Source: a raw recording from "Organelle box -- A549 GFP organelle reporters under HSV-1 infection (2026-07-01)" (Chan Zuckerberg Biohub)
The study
Live A549 human lung adenocarcinoma cells, each well carrying one GFP-tagged organelle marker, were left uninfected or given mCherry-tagged herpes simplex virus 1 (HSV-1) at MOI 3, and imaged on a spinning-disk confocal.

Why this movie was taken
It is one of 9 uninfected control fields (well A4) for the ACTB marker, to compare with 16 infected fields (well B4). Nobody chose it for what it shows. Top left: GFP-ACTB (actin cytoskeleton), a maximum projection that may not span the cells' whole depth. Top right: label-free phase, one plane. Bottom left: the virus's mCherry channel, one plane; no virus was added here. Bottom right: Hoechst (DNA), one plane. Seven frames, at 0, 3, 6, 9, 12, 15 and 18 h after virus was added to the infected wells; 0.351 µm per pixel. Cells can move, divide or detach unseen between frames. Fluorescence is shown at gamma 0.7 with fixed contrast, and the brightest parts can saturate. Bleaching, drift and focus are uncorrected. Fields of one well may overlap and are not independent replicates.

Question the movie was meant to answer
Without virus, how do the actin reporter, cell shape, nuclei and signal in the mCherry channel look over 18 h, and does anything change?

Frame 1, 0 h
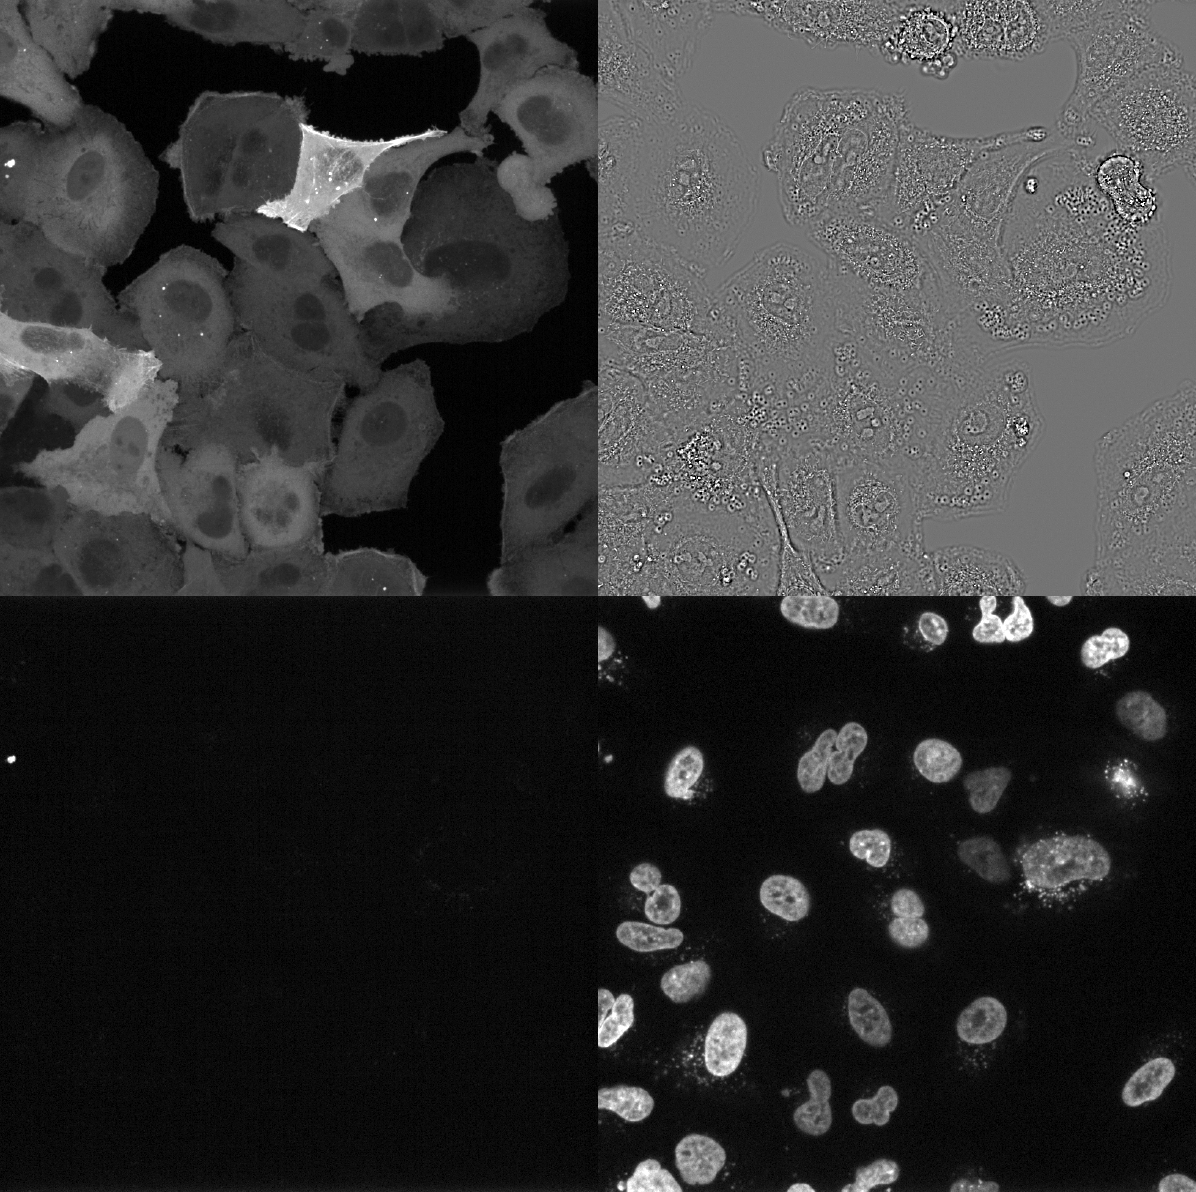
A549 cells, derived from human alveolar epithelium, hold their shape with actin that cycles between soluble monomers and filaments: filaments built at the margin push the membrane out, while cortical bundles and adhesions pull against them. GFP-ACTB joins both pools. Here it fills the cytoplasm diffusely, leaves most nuclei darker, and concentrates along free edges and short spikes, so much of the reporter is probably unpolymerised. A few cells are far brighter than their neighbours and one at the lower left is almost GFP-negative, which more likely reflects uneven reporter expression than filament content. As the uninfected control, this well tests how much actin, shape and nuclei change without HSV-1.

The cells begin as flat, spread islands, with about a fifth of the field open to migrate or divide into. Most nuclei are in interphase, with no clear mitotic chromosomes. Several are lobed or paired and one is giant, suggesting past faulty divisions and polyploidy. Hoechst puncta beside some nuclei are probably dye trapped in lysosomes, though mitochondrial DNA is possible.

Two cells are not spread. On the giant cell's border a refractile, dumbbell-shaped body carries GFP and granular Hoechst; it may be a rounded or dividing cell standing above the Hoechst plane, or a dying one. At the upper edge a rounded cell with a small nucleus is blebbing, so it may be dying.

The mCherry channel is nearly empty. Its one bright speck also appears with GFP and Hoechst, suggesting autofluorescent debris; a very faint trace around the giant nucleus is probably autofluorescence too.

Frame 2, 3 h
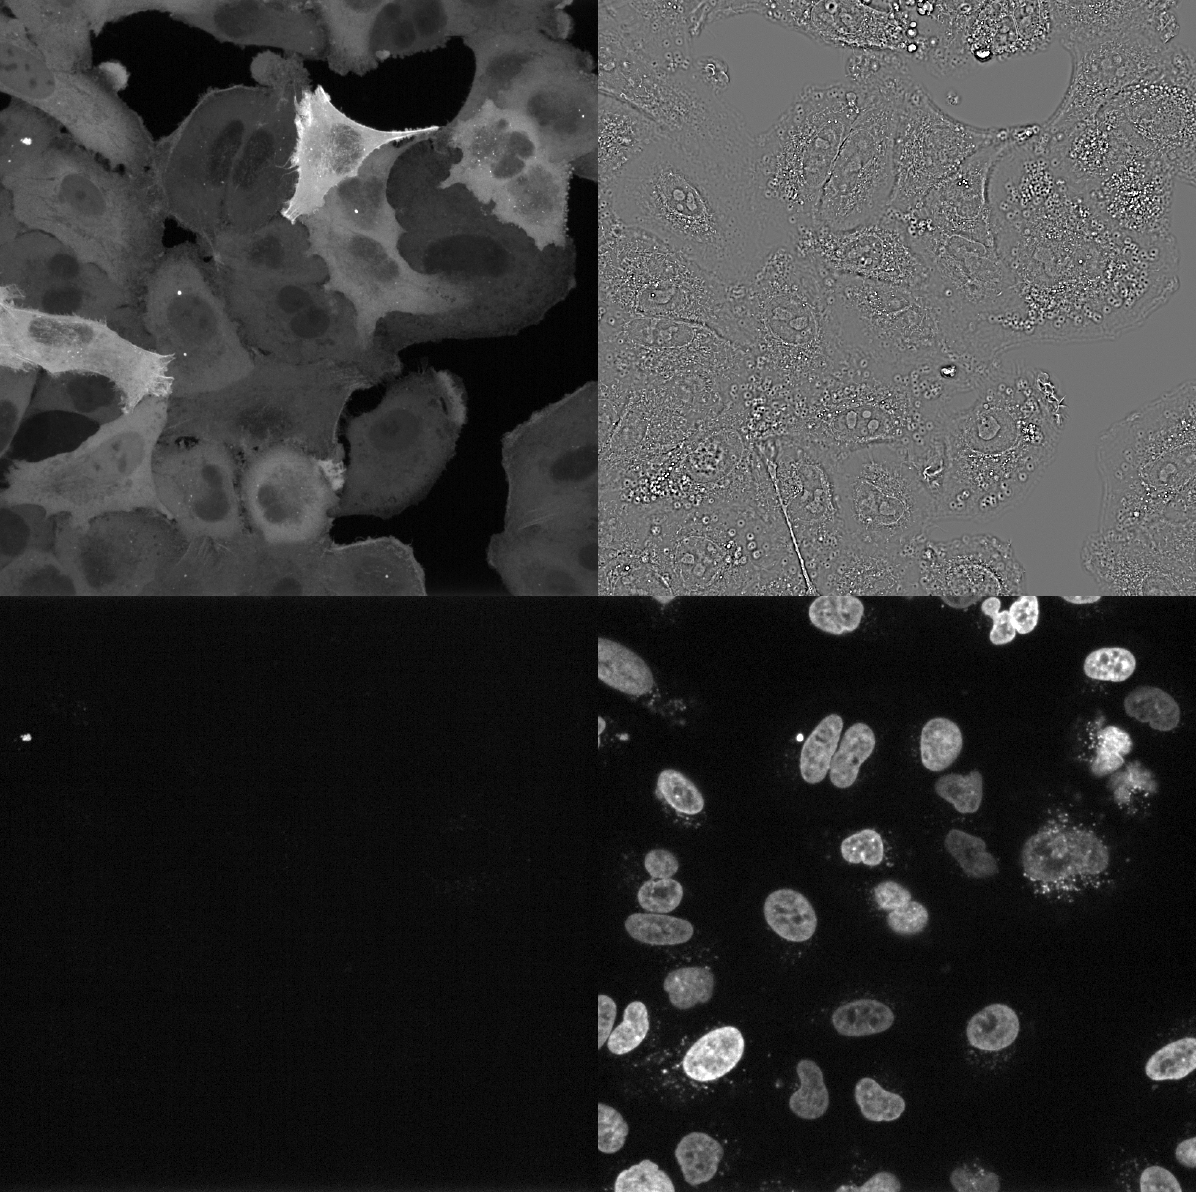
The islands are spreading and rearranging without any sign of collective injury; open substrate has fallen from about 22% to 15% of the field. A cell at the upper left has pushed into the upper opening and met the cell with paired nuclei, while another advancing margin now bridges this opening and splits it in two. The brightest cells keep spiky, actin-rich margins. A cell at the lower right carries a bright, folded edge, probably a ruffle where new filaments lifted the membrane instead of advancing it.

The dumbbell on the giant cell's border has become two flat masses with adjoining lobed nuclei, still flanked by Hoechst puncta and with nearly equal GFP-ACTB in the cytoplasm around each. It was therefore alive, and was probably either finishing a division or rounded above the Hoechst plane before reattaching. The blebbing cell at the upper edge is no longer in its place, where refractile beads remain; it may have died, though it could have crawled out of view.

Elsewhere interphase nuclei turn and change outline. A phase-dark cleft now runs between the paired nuclei of the upper cell, so these are probably two adjoining cells, perhaps sisters, and not one binucleate cell; both nuclei are smoother, probably reshaped by spreading. No mitotic chromosomes are visible. The mCherry channel stays nearly empty, its speck having shifted along with its GFP counterpart, as debris would.

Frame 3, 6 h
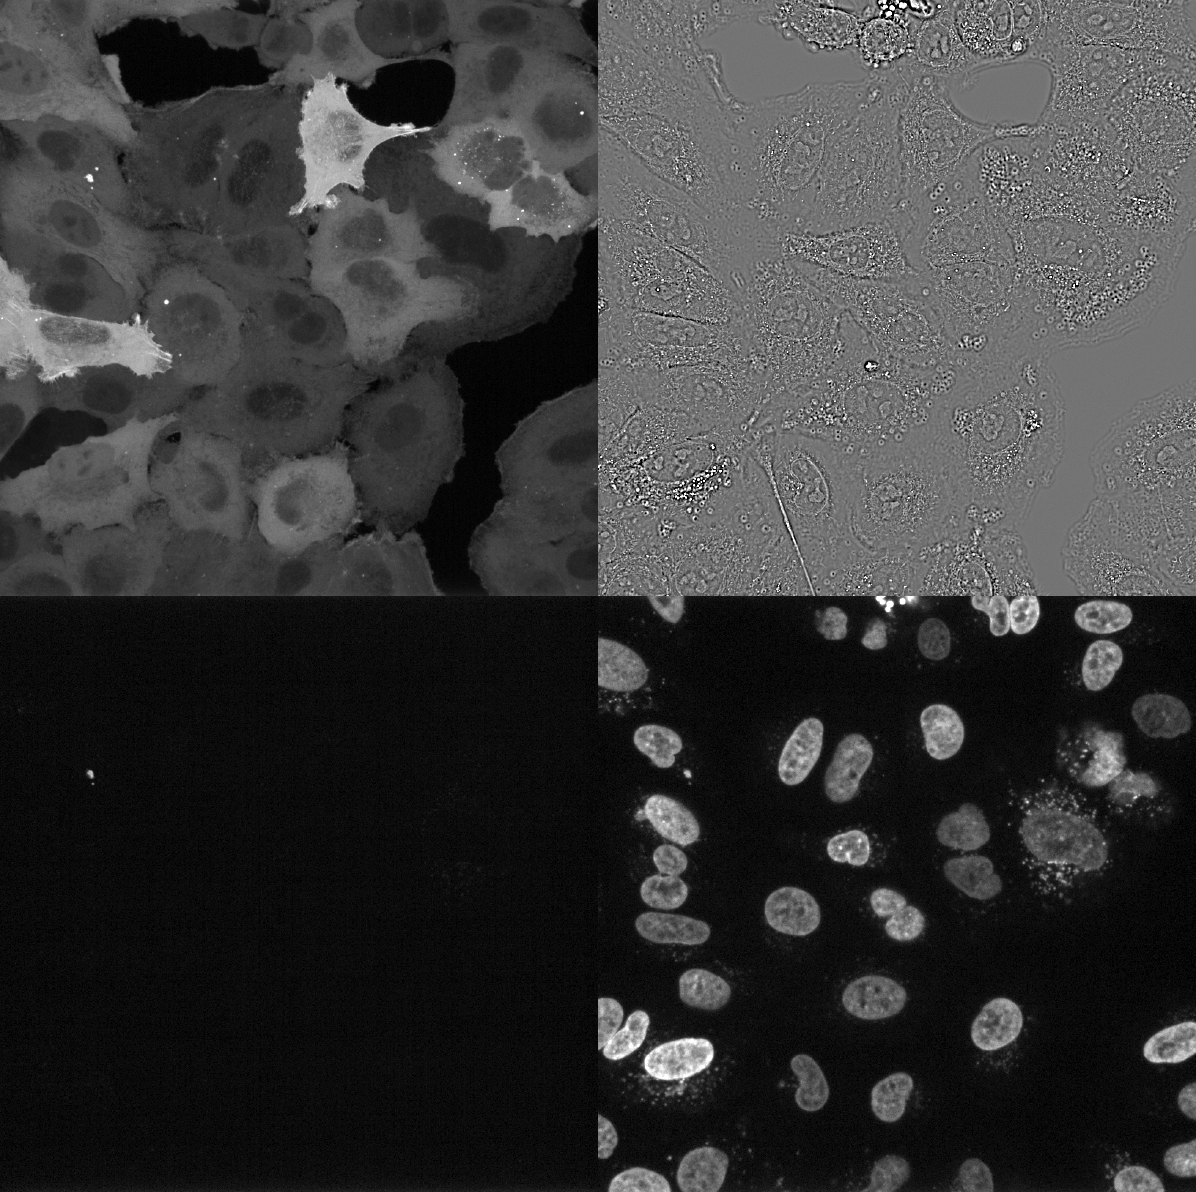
The cells keep closing open substrate, now down to about a tenth of the field, as expected of healthy spreading epithelium. At the lower right, the cell with the folded edge has laid down a broad, flat lamella, and the facing cell has advanced too. The fold was thus transient, and the same margin can switch from lifting to advancing. Both halves of the upper opening have shrunk as neighbours moved in.

The paired upper nuclei have moved about 6 µm farther apart without mitotic chromosomes, probably because the two adjoining cells are spreading away from each other. On the giant cell, a spiky, actin-rich border now separates the two lobed nuclei, favouring a pair of cells over one, and the outer cell is becoming the brighter of the two in GFP-ACTB.

At the upper edge, two small nuclei in granular, partly rounded cells replace one large nucleus; a division between frames is plausible but unproven. Beside them, intensely Hoechst-bright fragments within a refractile cluster are probably an apoptotic remnant, so some death may occur without virus.

The mCherry channel remains nearly empty; its autofluorescent speck moved about 25 µm, probably carried by a cell.

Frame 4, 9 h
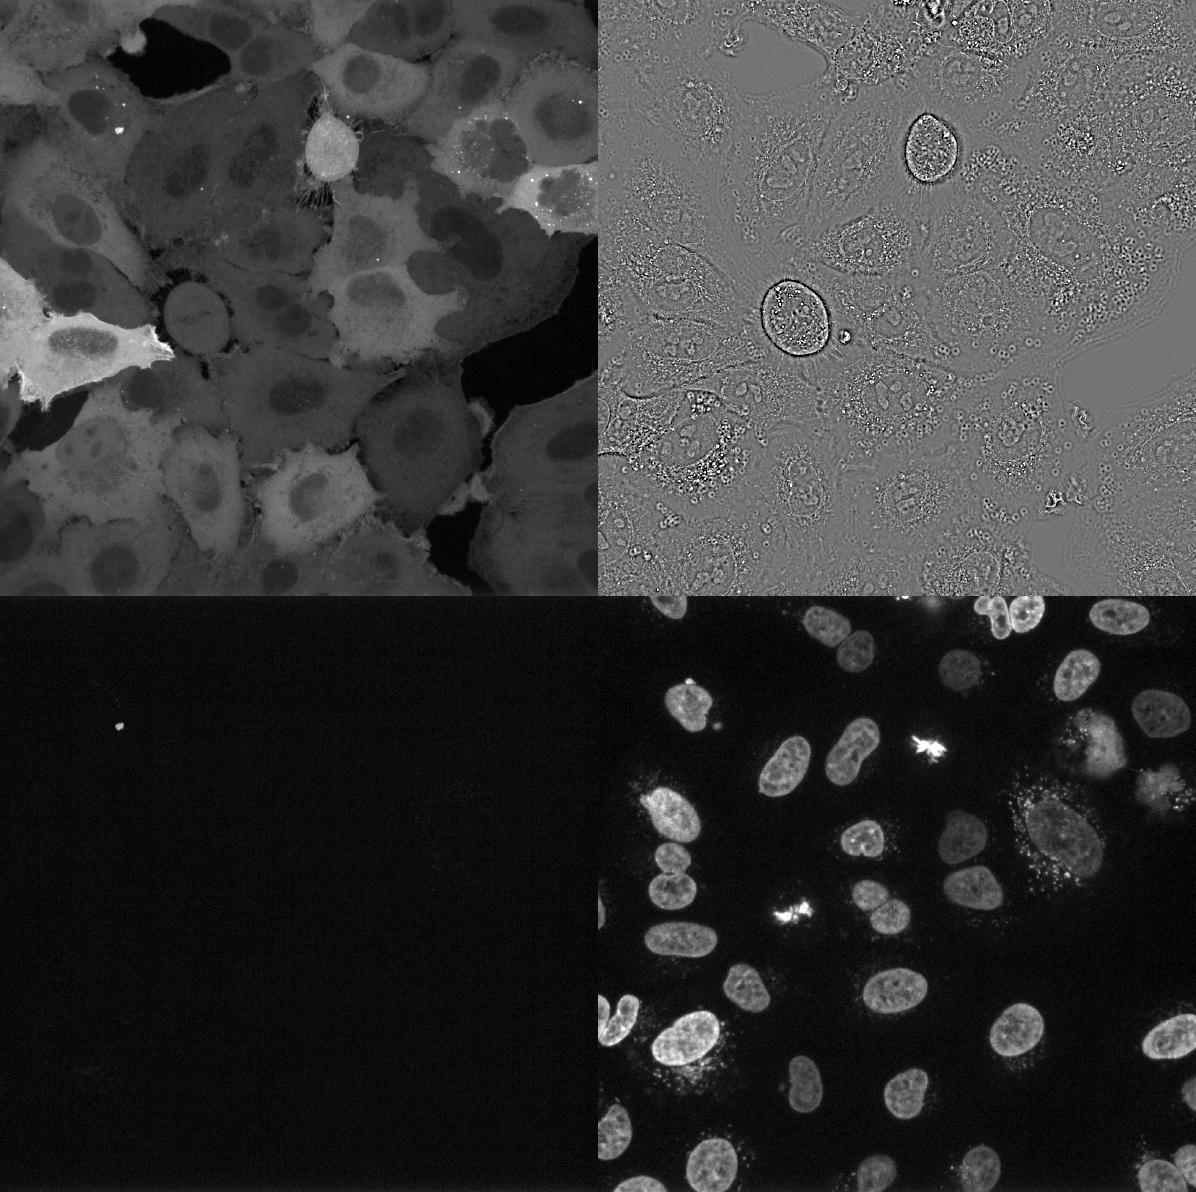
Two cells have entered mitosis, the first clear chromosome condensation here. One is the bright, spiky cell that bordered the upper opening; the other lies near the centre. Both have rounded into refractile ovals about 25 µm across as Hoechst collapsed into dense, jagged chromosome clumps. GFP-ACTB now surrounds the chromosomes without a dark nucleus, consistent with nuclear envelope breakdown. The central cell's clump is more plate-like, suggesting late prometaphase or near metaphase; anaphase is not visible. In other mitotic cells, cortical actomyosin and osmotic pressure drive rounding while integrin-bearing retraction fibres keep the cell tethered (PMC7423972); here, thin processes radiating from both cells across newly bared substrate are probably such fibres, marking the old footprint.

Neighbours have closed the half of the upper opening beside the bright cell, while the half toward the upper left persists; the facing lower-right cells now touch, leaving gaps above and below the contact. Folds have returned along the broad lamella, so its edge probably alternates between advancing and ruffling.

On the giant cell's border, a thin Hoechst-positive thread now spans the gap between the two lobed nuclei as they draw apart, possibly a chromatin bridge.

The two small upper nuclei are larger and smoother in flatter cells, strengthening the division reading. mCherry shows only the speck, travelling alongside one cell's nucleus, and the faint trace around the giant nucleus.

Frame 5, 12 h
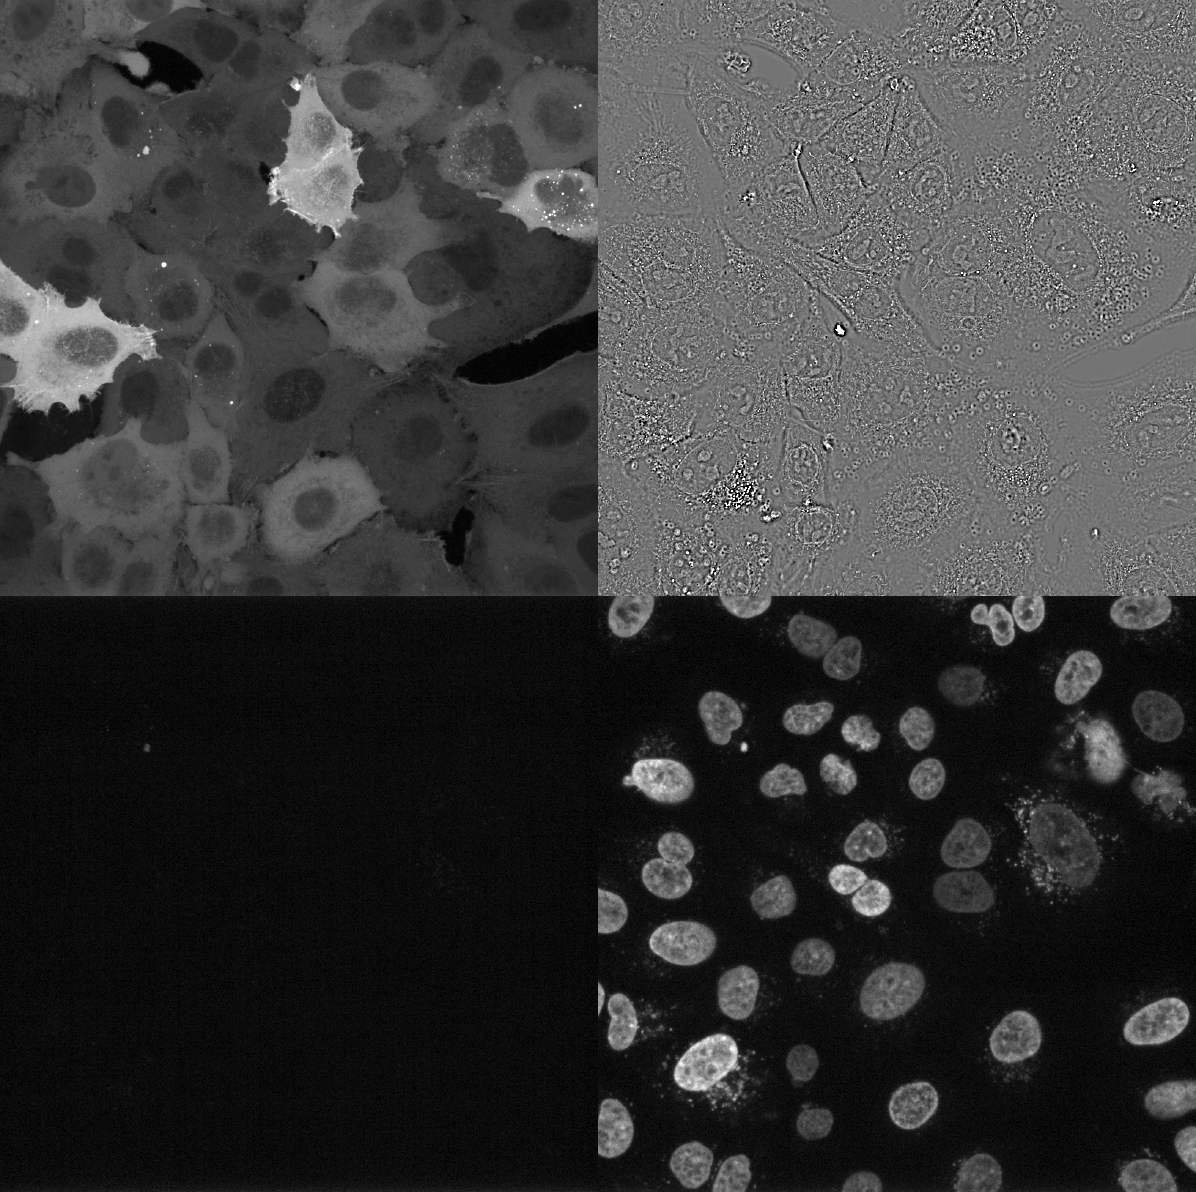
The two mitotic cells have divided, and division proves commoner than one frame could show. The bright cell is now a spread, spiky pair, and the central cell gave two flat daughters whose rounded nuclei exclude GFP-ACTB again, consistent with rebuilt nuclear envelopes. Beside the bright pair, four small nuclei replace two elongated interphase nuclei, so both adjoining cells there probably completed mitosis between frames, close together in time as sisters might. The lumpier chromatin of two of the four suggests a more recent exit, and straight phase-dark clefts probably mark new borders between daughters. Lower down, one small-nucleated cell is now two, with a similar split likely at the lower left.

As mitotic rounding relaxes, daughters probably rebuild adhesions and actin-rich edges, which would explain the bright pair's spikes.

Open substrate is down to about 2% of the field: the lower-right gap has narrowed to slits, the upper-left opening has shrunk, and the lamella's folds have gone, supporting alternating ruffling and advance. The Hoechst thread between the lobed nuclei persists. Apart from the now-dimmer autofluorescent speck and the faint trace around the giant nucleus, mCherry stays nearly empty: uninfected cells keep proliferating and spreading.

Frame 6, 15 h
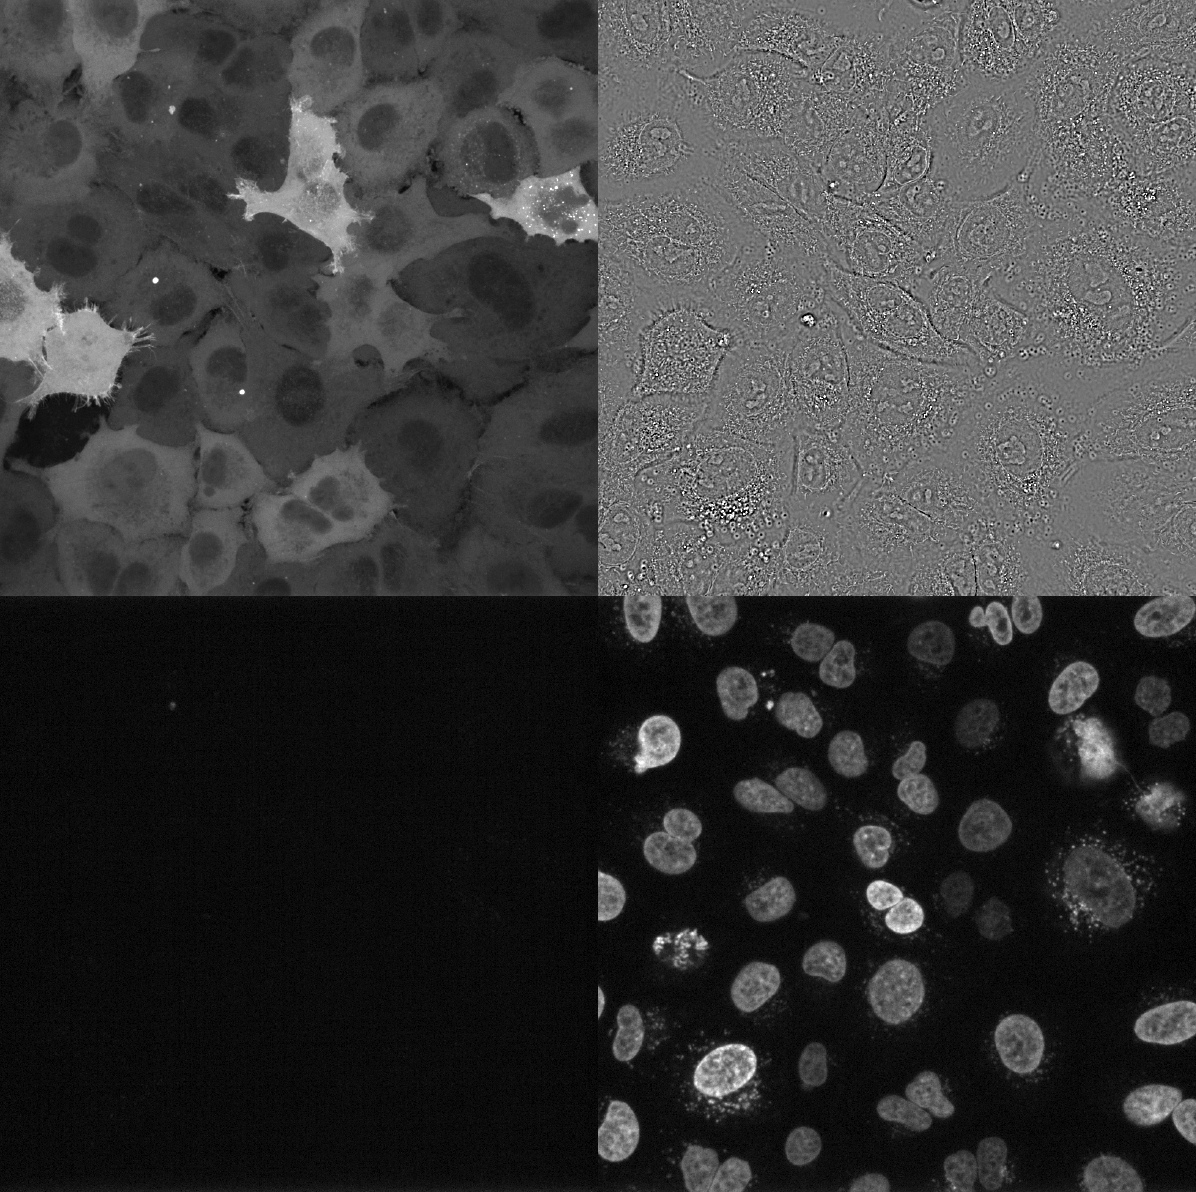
Division continues into late culture, now catching one cell at an earlier step than the 9 h pair. A bright, spiky cell at the lower left, lying against the almost GFP-negative cell, has entered prometaphase: its oval interphase nucleus has become a loose ring of separate chromosome clumps, and GFP-ACTB fills the former nuclear space. The cell has contracted but is still angular, so rounding seems incomplete; its fine projections may be partly retraction fibres.

Elsewhere, two smaller nuclei replace one in a cell near the upper right, in a dim-nucleated cell beside the giant cell, at the lower edge and in the moderately bright lower-central cell. Unseen mitoses are likely. The lower-central pair looks like one cell in GFP, but a thin phase-dark cleft and a brighter GFP line run between its nuclei, as between other recent daughters, so cytokinesis has probably occurred while the two still adhere closely.

The lumpy nuclei from 12 h are smoother, as expected when post-mitotic chromatin decondenses. The thread between the lobed nuclei persists. The upper-left opening and the lower-right slits have closed, so the cells now form an essentially continuous sheet. mCherry still shows only the drifting autofluorescent speck and the faint trace around the giant nucleus.

